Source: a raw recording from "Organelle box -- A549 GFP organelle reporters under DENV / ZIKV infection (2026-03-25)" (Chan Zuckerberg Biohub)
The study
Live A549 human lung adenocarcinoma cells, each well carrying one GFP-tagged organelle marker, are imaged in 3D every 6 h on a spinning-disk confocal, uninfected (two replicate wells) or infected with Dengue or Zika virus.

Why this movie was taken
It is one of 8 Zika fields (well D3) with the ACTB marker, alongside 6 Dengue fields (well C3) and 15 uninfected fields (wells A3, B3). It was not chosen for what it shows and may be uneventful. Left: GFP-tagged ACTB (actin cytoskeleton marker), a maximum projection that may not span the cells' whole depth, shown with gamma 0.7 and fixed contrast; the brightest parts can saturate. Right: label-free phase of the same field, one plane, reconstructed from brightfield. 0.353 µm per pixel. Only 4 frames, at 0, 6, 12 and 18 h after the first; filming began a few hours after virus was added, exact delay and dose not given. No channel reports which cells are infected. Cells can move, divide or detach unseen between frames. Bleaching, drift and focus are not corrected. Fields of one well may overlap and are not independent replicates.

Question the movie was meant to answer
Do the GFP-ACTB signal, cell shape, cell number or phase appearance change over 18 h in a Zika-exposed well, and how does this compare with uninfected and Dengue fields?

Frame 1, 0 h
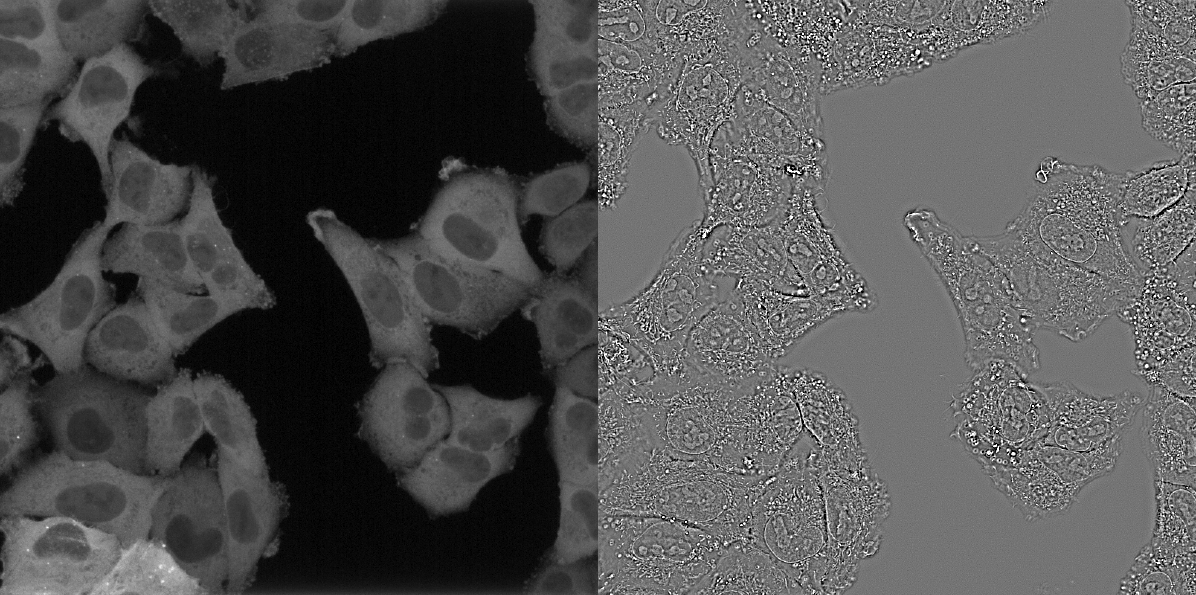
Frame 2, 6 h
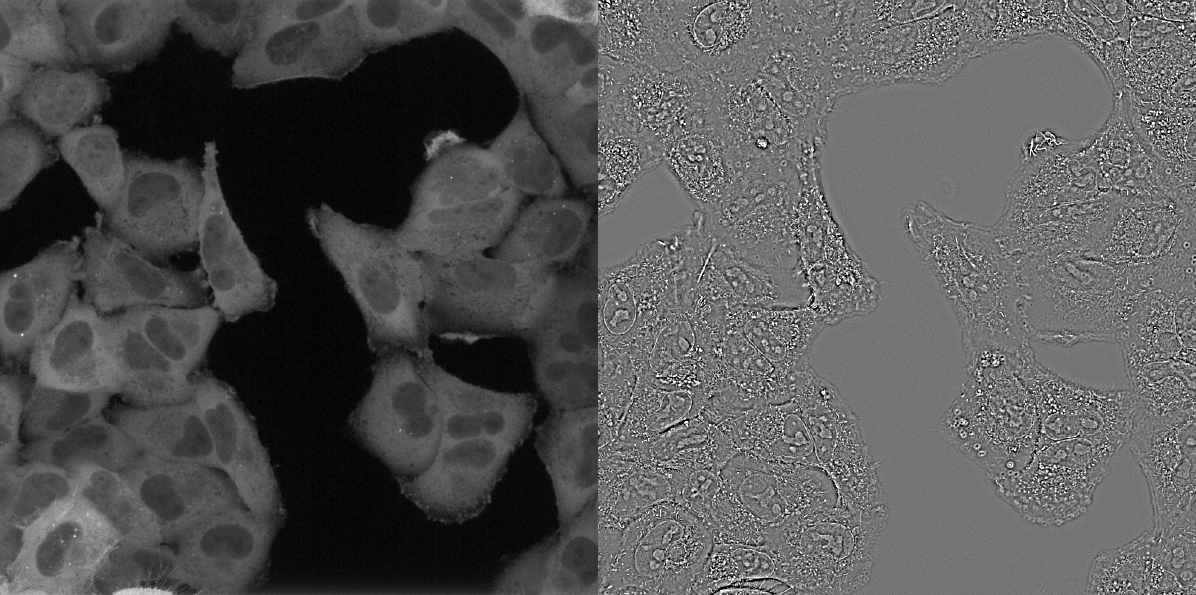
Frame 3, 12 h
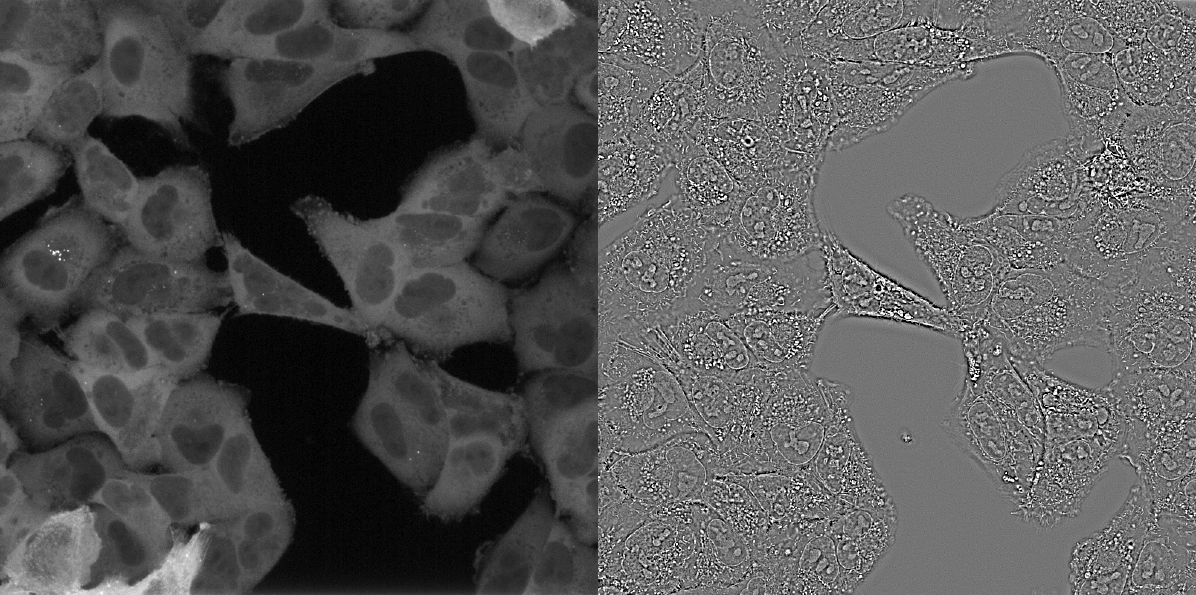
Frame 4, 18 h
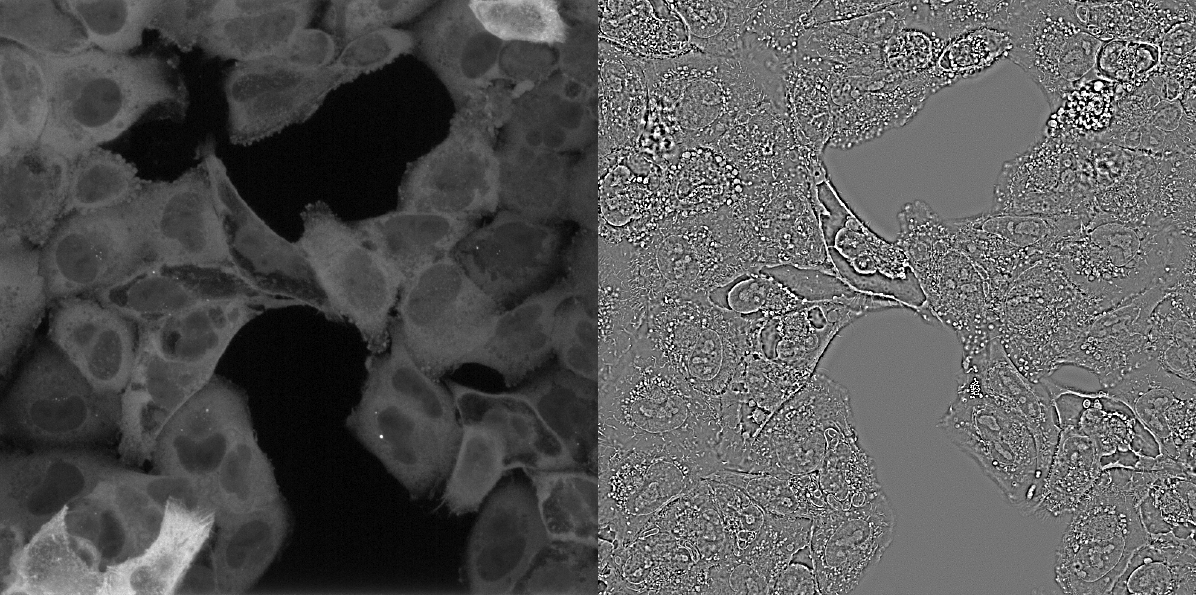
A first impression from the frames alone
Large, smooth, actin-excluding compartments appear within 6 h in separate clusters of still-attached cells. At 18 h several cells contain sharply bounded areas, smooth in phase and darker in GFP-ACTB than their nuclei, with granular cytoplasm pressed into islands or rims. At 12 h the same regions held at most small granular patches. The cells remain attached and do not round up, so this looks more like swelling of an internal compartment than general collapse. Zika is known to swell ER-derived vacuoles in other cells, and the compared uninfected and Dengue fields lacked comparable ones. Macropinosomes, swollen endosomes, or very thin lamellae or gaps bounded by thicker rims could look similar in a projection.

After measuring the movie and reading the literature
Giant vacuoles fill some Zika-exposed lung cells
In 3 of 3 fields of one Zika-exposed well, and 0 of 3 comparison fields, some lung cells still attached to the dish contained large clear compartments by 18 hours of filming, resembling vacuoles already described for Zika in other human cells.

What could not be tested comes first: there is no z-stack, viral marker, ER marker or tracking here, all Zika fields share one well, and scoring was unblinded.

Seen: at 18 h at least 4 cells of the main field (the bridging cell, two left-island neighbours, one lower-right cell) contain broad areas that are smooth in phase, sharply rimmed and darker in GFP-actin than nuclei. Nucleus and granular cytoplasm are pressed into an island or to the edge, and the cells stay spread. At 12 h no lumen of that size was visible in those places, though the lower-right cell already had mottled dark patches and a small smooth body.

Five of 8 hand-placed discs gave linearised GFP of 0.061-0.067, against 0.103-0.138 over nuclei and 0.006 over open substrate; the other three (0.109-0.177) were judged off-target after the fact. The areas are therefore not open gaps. A maximum projection could still make a thin lamella framed by thick rims look like a lumen, and this is unresolved for the long bridge and left-island areas. It explains less well the rounded, separate lumens beside a nucleus in ZIKV_6 and the lumens at both ends of a nucleus in ZIKV_8. Bleaching was slight; a focus contribution to phase contrast is not excluded.

By eye the change is in 3 of 3 Zika fields and 0 of 3 comparison fields: one from each uninfected well and one Dengue. ZIKV_8 has a small lumen already at 12 h. The detector is weak evidence: 3, 3 and 4 hits against 0, 1 and 0, where the control hit, an edge strip, covers as much area as the ZIKV_8 hits, and some uninspected hits occur at earlier times. An earlier detector failed on visible cases.

The likeliest explanation is known biology, Zika-associated ER-derived vacuolization (about 55%). The nearest paper opened reports strong vacuolization in Zika-infected myoblasts; neural progenitors show it too, and citing papers attribute massive vacuoles in HeLa cells, fibroblasts and astrocytes to Monel et al. 2017, which I could not open. An A549 study reports Zika cytopathic effect, with no vacuoles in the passages returned. Nine searches found no live A549 description of these vacuoles. What remains new is only that setting.

Swollen macropinosomes are a real rival (20%), since A549 vacuolate by that route under a drug (abstract). The observation is confirmed; the first reader's ER interpretation is plausible, unproven. Deciding tests: the z-stack, an ER marker with dextran uptake, viral antigen, and blind scoring across more wells.

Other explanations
Probabilities are exclusive and sum to 100% with the 55% above.

1. Swollen macropinosomes or endosomes (methuosis-like), virus-triggered or not: 20%. For: smooth lucent lumens; A549 vacuolate this way under a drug (PMC9267113, abstract only). Against: nothing specific; untested without dextran or endosome marker.

2. Thin lamellae or intercellular spaces framed by thick rims: 10% for the set, higher for the long bridge and left-island areas. For: elongated shapes; residual GFP fits a lamella. Against: rounded lumens in ZIKV_6, lumens flanking a nucleus in ZIKV_8, no such rims seen in the comparison fields.

3. General swelling or retraction of dying cells: 8%. For: blebbing and rounded cells in the Zika fields. Against: vacuolated cells stay spread and keep GFP in the rim and nuclear region.

4. Local or well-level stress unrelated to virus: 5%. For: one Zika well. Against: 0 of 3 fields from three other wells, but too few to exclude it.

5. Focus, projection or display artefact: 2%. Phase contrast rises at 18 h; yet GFP darkening and phase smoothness coincide, with normal neighbours in the same frame.

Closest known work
Nearest opened: PMC7508361. Zika-infected human myoblasts show strong vacuolization at 48 h by electron microscopy, without caspase 3/7 activation, called paraptosis-like. Same: virus and vacuolated human cells. Differs: myoblasts, fixed EM, infection verified. Left as new here: only the A549 setting, with live GFP-actin and phase showing actin-poor lumens, in one well.

PMC9555206 (opened): vacuoles in Zika-infected human neural progenitors, more at 72 h, reduced by heparin; it states that Monel et al. saw massive vacuolization in HeLa, foreskin fibroblasts and astrocytes.

PMC6971992 (opened): review; ER-derived vacuoles seen by time-lapse and EM, inhibited by a class I PI3K/Akt inhibitor, not affected by a pan-caspase inhibitor.

PMC9431523 (opened): Zika cytopathic effect in A549 by impedance and light microscopy; same cells and virus, no vacuoles in the passages returned.

Monel et al. 2017, PMC5470047: the primary report; could not be opened, known only through the papers above.

PMC9267113 (not opened, abstract): methuosis in A549 under Jaspine B.

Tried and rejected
First automatic detector returned zero everywhere, including visible vacuoles, so its negatives were discarded. The second misses many visible lumens and flags a field-edge strip in an uninfected field plus uninspected patches at earlier times, so it is not used for frequency. Block ROIs overlapped rims. Three of 8 main-movie discs were set aside after seeing their values. Folder 'other9' could not be tied to a named movie. DENV_7 could not be opened, limit reached. Uninfected1_6 at 12 h is dark and defocused at left and was not used for absence then. Clustering was not tested against chance.

